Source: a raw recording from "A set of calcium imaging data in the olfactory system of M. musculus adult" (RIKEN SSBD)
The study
In vivo two-photon GCaMP imaging of the adult mouse olfactory system, at sensory neuron cell bodies, their axon terminals in glomeruli, and mitral/tufted cells. The collection was made to compare activity during nasal airflow (natural breathing, artificial sniffing or continuous flow) and during odors at several dilutions.

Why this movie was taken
It is one odor trial of many, in the olfactory bulb of a living, tracheotomized mouse. The indicator is GCaMP3 (brighter when calcium rises); the structures are inferred to be mitral/tufted dendrites in glomeruli. Inferred conditions: butyric acid 1:100, artificial sniffing at one cycle per 0.6 s. Exposure lasts 12 s; onset, not recorded, is estimated at about 55 s. Both panels show the same 199 x 24 µm strip, 0.66 µm per pixel. Top: fluorescence, lightly smoothed. Bottom: dF/F against the 48-53 s mean, blurred by 4 µm (black no change; red +30%, yellow +80%, white +150% or more; blue -25%, cyan -50%). 270 frames, each the mean of 3 scans, 0.104 s apart, cover 48.0-75.9 s of an 81 s recording. Detector offset was not subtracted; no motion or bleaching correction.

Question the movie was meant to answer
Does fluorescence in this strip change around the odor exposure or with the sniff cycle, and if so where, when and in which direction?

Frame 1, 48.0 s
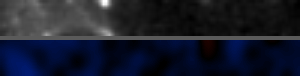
The strip probably crosses one glomerulus, or parts of several, in the olfactory bulb, where sensory axons carrying the same receptor release glutamate onto the apical dendritic tufts of mitral and tufted cells. In other work, airflow alone can drive these inputs, at least partly because sensory neurons respond to mechanical stimulation as well as odor [PMC7378796]. Local interneurons then shape the output, so a mitral/tufted cell can be excited, suppressed or locked to the sniff. GCaMP3 reports the resulting calcium with a lag of tenths of a second, which will smooth a 0.6 s sniff rhythm. Because the mouse is tracheotomized, nasal flow is set separately from its breathing, and butyric acid will soon be added to that flow.

The tissue is now in its pre-odor state. Labelled neuropil with faint oblique processes fills roughly a third of the strip and ends near two compact bright profiles, probably thick dendrites or parts of cell bodies; the rest is dim, with little indicator. Calcium signal sits slightly below its own baseline mean across the labelled neuropil, most clearly in one patch, and across most of the dim tissue too. That could be a low phase of the sniff cycle, a spontaneous lull or slight movement; one frame cannot separate them.

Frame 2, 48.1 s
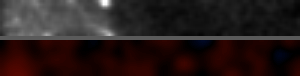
The neuropil has swung from slightly below its baseline to slightly above it within 0.1 s, still well before the estimated odor onset. The patch that was lowest at 48.0 s now shows one of the clearest rises. If this is calcium, the likeliest source is a burst of airflow-driven glutamate release onto the mitral/tufted tufts, and GCaMP3 can begin to rise this fast: its rise time is about 60 ms in heart cells [PMC4630588].

The dim, sparsely labelled tissue rises at the same time. Two explanations fit a change shared by both: sparse dendrites there may receive the same airflow-timed input, or brain pulsation may be shifting the focal plane. The compact bright profiles stay in place, so there is no sideways jump, but a change of depth cannot be excluded. Repetition at 0.6 s without matching displacement would support sniff coupling.

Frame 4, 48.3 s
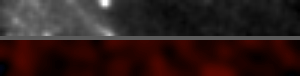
The mitral/tufted neuropil has passed the crest of a small swing. Its signal climbed for another 0.1 s, to about +10% at 48.2 s, then by 48.3 s fell about halfway back toward baseline. A fall of this size in 0.1 s is possible for calcium: GCaMP3 decays in about 220 ms in heart cells [PMC4630588], so speed does not exclude a pulse of airflow-driven glutamate release. The sparsely labelled tissue rose and fell with it, with a shifting pattern of patches, which fits either input shared by both regions or slight tissue pulsation. Half a sniff cycle is too short to reveal a rhythm.

The oblique process is distinct again and runs into the compact profile at the neuropil border. That profile is therefore more likely a stretch of thick dendrite, perhaps a mitral/tufted apical dendrite, than a cell body. Its sharpening without displacement fits a small focus change, though noise could do the same.

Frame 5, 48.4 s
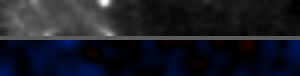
The mitral/tufted neuropil has dropped from slightly above its baseline to slightly below it in 0.1 s, back to roughly where it stood at 48.0 s. The fall since the 48.2 s crest continues at a pace GCaMP3 could follow if a brief pulse of calcium were being cleared after airflow-driven release ended; active inhibition is not needed to explain it.

The sparsely labelled tissue also falls overall, though more patchily, with a few spots staying above baseline. The dip is more uniform across the labelled neuropil, but the brighter tissue is also less noisy. The oblique process is fainter again while its thick end stays in place, so a slight focus shift remains an alternative.

The mouse's own breathing, separate from nasal flow, or its heartbeat could also move the brain, and one swing does not establish a rhythm.

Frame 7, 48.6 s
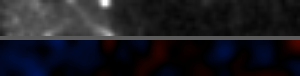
The mitral/tufted neuropil has passed the low point of its swing: its signal bottomed near 48.5 s at almost -10% and recovered part of the way by 48.6 s. If the swing is airflow-driven, this is dendritic calcium clearing between two puffs of glutamate release and then beginning to rise with the next. The crest at 48.2 s and the low at 48.5 s are half a 0.6 s sniff cycle apart, as that would require, but one cycle cannot show that it repeats.

The sparsely labelled tissue dipped with the neuropil and is now a mixture of small rises and falls, within its noise, so the two regions still move together. The oblique process is clear through both the dip and the recovery, so dimming does not simply track loss of focus. A small rise beside the thick bright profile could reflect a sub-micrometre sideways shift of the tissue.

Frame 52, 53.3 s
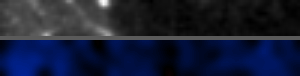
The mitral/tufted neuropil is still in its pre-odor state after 5 s, with no sustained calcium rise or suppression, but its signal is pulsing steadily. Crests recur from 48.8 to 53.0 s at an average spacing of 0.60 s, about 10% either side of baseline, and 53.3 s is a low phase of this cycle. The period matches the artificial sniff, so each puff of air is probably driving a little glutamate release onto the tufts even without odor, as reported for many tufted and some mitral cells under airflow alone [PMC7378796].

The sparsely labelled tissue pulses in phase, within about 0.03 s, as expected if sparse dendrites there receive airflow-timed input too; light from out-of-focus neuropil could also contribute. Movement is a weaker explanation: the upper thick profile has drifted by under 1 µm and its position does not oscillate detectably with the pulses (less than 0.1 µm), although depth changes paced by sniff pressure are not excluded.

An odor response would have to outlast or exceed this rhythm.

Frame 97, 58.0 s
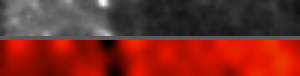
Butyric acid has probably reached the nose, and the mitral/tufted neuropil has moved into a raised, pulsing state. Its airflow-sized pulses continued until 54.9 s; from about 55.1 s its signal climbed to roughly +55% by 55.4 s, within the first sniff, and has since pulsed every 0.6 s without returning to baseline. At 58.0 s it is falling from a 57.7 s peak of about +50%. Odor-driven glutamate release from sensory axons is the likely cause, and a 0.3 s climb suits GCaMP3.

The sparsely labelled tissue responds later: it begins about 0.2 s after the neuropil, needs two or three sniffs to reach its full height, then peaks 0.12-0.15 s after each neuropil pulse. Before odor the two pulsed together. Compared with that earlier rhythm, the neuropil now peaks nearly 0.1 s earlier in the sniff and the sparse tissue slightly later, so odor has changed timing as well as size. This fits dendrites of different glomeruli with different input, and is hard to produce by one shared movement or brightness change.

The upper thick profile saturates the display, so its steadiness says little about its cells.

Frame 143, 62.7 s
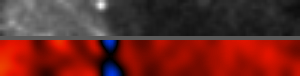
The mitral/tufted neuropil is still in its raised state 7-8 s after the estimated onset, and its input is paced by the sniff: every 0.6 s cycle since 58.0 s carries one pulse. In the latest, the signal is lowest near 62.2-62.3 s, jumps by 62.4 s, peaks at 62.5 s at about +40% and falls by 62.7 s. Each sniff probably triggers fresh glutamate release from butyric-acid-driven axons. Peaks have declined modestly, from about +50% at 57.7 s, which could be mild adaptation of sensory neurons or a change of sampled tissue. The fall after each peak is slow enough for GCaMP3 clearing calcium.

The sparsely labelled tissue again follows, still low at 62.4 s and highest near 62.6 s, and does so in every cycle of this interval. That strengthens the case for distinct time courses, perhaps different glomerular inputs.

The apparent decrease beside the thick profiles persists through the cycle and is probably not inhibition: the upper profile has drifted from about 1 to more than 2 µm off its starting place, leaving its former position darker. The drift is gradual while the pulses are fast, so it does not make them, but it makes fine banding in the neuropil unreliable.

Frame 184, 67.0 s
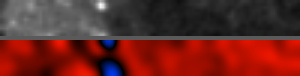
The mitral/tufted neuropil still responds to each sniff about 12 s after the estimated onset, close to the expected end of exposure. Its signal falls to about +10% at 66.5 s, rises to about +40% by 66.7 s, holds through 66.8 s and drops again by 67.0 s. Peaks have stayed level since 62.5 s, so butyric-acid-driven glutamate release continues without further run-down. The response at this stage is mostly a train of sniff-timed pulses, with only a small calcium elevation left between them. The 0.3 s fall is compatible with GCaMP3 decay between puffs, so it need not be movement.

The sparsely labelled tissue is lowest around 66.6-66.7 s, as the neuropil climbs, and highest at 66.9 s. The same order, by 0.12-0.16 s, recurs in every sniff of this interval, so chance is excluded. Since slow drift cannot produce a delay repeated each cycle, later-timed dendritic input is the better reading. Its peaks were lower around 65 s than near 58 s, so this region may adapt more.

The tissue is displaced by up to about 3 µm and wavers by a micrometre, yet pulse height does not rise with displacement, so drift is not the source of the response.

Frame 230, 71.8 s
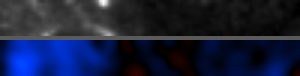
The mitral/tufted neuropil has lost both its odor pulses and its ordinary airflow pulses. After the 66.7 s pulse no further one came: its signal decayed with a half-time near 0.25 s, as GCaMP3 allows, to a flat floor about 20% below baseline by 68.4 s. No sniff rhythm is detectable in it from 68 to 71 s, and only a faint one is returning by 71.8 s, with one patch about 25% down.

The sparsely labelled tissue went on pulsing every 0.6 s, so the airflow probably continued. Its response also outlasted the neuropil's, returning to baseline near 69.5-70 s. A rhythm lost in the bright neuropil but kept beside it cannot be brain pulsation or a shared brightness change. The pre-odor pulses in the neuropil were therefore mainly calcium driven by airflow.

Baseline included those pulses, so their loss alone could account for much of the fall below it. Tired sensory neurons are a likely cause: after a 30 s odor exposure in other work, glomerular habituation arose in the nose [PMC4585128]. Lingering interneuron inhibition is not excluded. The thick profiles drifted back gradually by about 2 µm, too slowly to explain the rapid switch.

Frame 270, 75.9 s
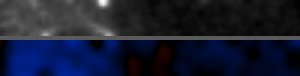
The mitral/tufted neuropil is regaining its response to airflow 8-9 s after the estimated odor offset. Small pulses recur every 0.6 s and have grown since 71.8 s to roughly 40% of their pre-odor size. The signal remains below baseline through the cycle, about 16% down at the 75.5 s low and 8% down by 75.8 s, but its average is slowly rising. Pulses and average recovering together would fit sensory axons regaining airflow-driven glutamate release; waning interneuron inhibition could look the same. In other work, suppressed mitral/tufted calcium was nearly always accompanied by reduced glutamate input [PMC8059884], which favours the first. The recovery also argues against bleaching as the whole cause.

The sparsely labelled tissue pulses with the neuropil again, dipping near 75.5 s and recovering by 75.7-75.8 s, with its average close to or slightly below baseline. Its delay during odor has gone and both regions are back near their pre-odor timing in the sniff. The altered timing was therefore tied to odor input rather than to a fixed difference between the regions. The shared pulse need not be mechanical, since the neuropil lost it while its neighbour did not.

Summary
Sensory axons release glutamate onto mitral/tufted dendrites, and interneurons shape the resulting activity, which GCaMP3 reports as dendritic calcium. From 48 to 55 s the labelled neuropil and the sparsely labelled tissue pulsed together every 0.60 s, about 10% or less around baseline, probably driven by each puff of air. From about 55.1 s the neuropil climbed to +55% within 0.3 s, then pulsed with each sniff until 66.7 s, which matches the 12 s exposure. Its peaks declined modestly to about +40% by 62 s and then held. The sparse tissue started about 0.2 s later, built up over two or three sniffs and peaked about 0.14 s after the neuropil in each sniff.

After the last odor pulse the neuropil decayed to about 20% below baseline and lost its sniff rhythm from 68 to 71 s, while the sparse tissue kept pulsing and took until about 70 s to return. Neuropil pulses then regrew to roughly 40% of their earlier size. The tissue drifted slowly, by up to 3 µm at 63-67 s, and largely returned.

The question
Mostly answered. Fluorescence follows the sniff cycle before, during and after odor. It rises across most of the strip during the exposure, from about 55.1 s in the neuropil and slightly later beside it; afterwards it falls below baseline mainly in the neuropil. The local decreases beside the thick profiles are displacement, not inhibition. Butyric-acid-driven glutamate release is the likely cause of the rise. Movement is not: drift grew gradually, and three other trials of this field gave the same rise, pulses and undershoot without the 3 µm drift. Nor is the airflow rhythm simply mechanical, since the neuropil lost it while its neighbour kept it. Without a clean-air switch or a no-flow period, the odor and mechanical shares of each pulse remain unassigned, and the sniff trace itself is not recorded.

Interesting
1. Odor changed timing as well as size. Against the pre-odor rhythm the neuropil pulse moved 0.06-0.09 s earlier and the sparse tissue 0.03-0.06 s later; both were back by 73.5-76 s. The other three trials agree. Different glomerular inputs could do this; elsewhere, odor-excited mitral cells advance in the sniff cycle [PMC7378796]. High confidence in the shift, low in its circuit cause; repeat at several dilutions with a sniff trace, and image axon terminals to see whether the shift is already in the input.

2. The neuropil briefly stopped responding to airflow after odor. Its pre-odor pulses decay as if toward this same floor, so losing them may explain most of the undershoot without added inhibition. Sensory-neuron fatigue is a likely cause, since habituation after prolonged odor arose in the nose elsewhere [PMC4585128]. High confidence in the loss, moderate in the cause; image axon terminals, and block GABA receptors.

3. The sparse tissue outlasted the odor by 2-3 s and kept its airflow pulses. It could belong to another glomerulus whose receptors hold or release butyric acid differently, or to dendrites outside the glomerulus. Moderate confidence that it is separate dendritic calcium, since its signal is not a copy of the neuropil's; image a wider field and a second depth to identify it.

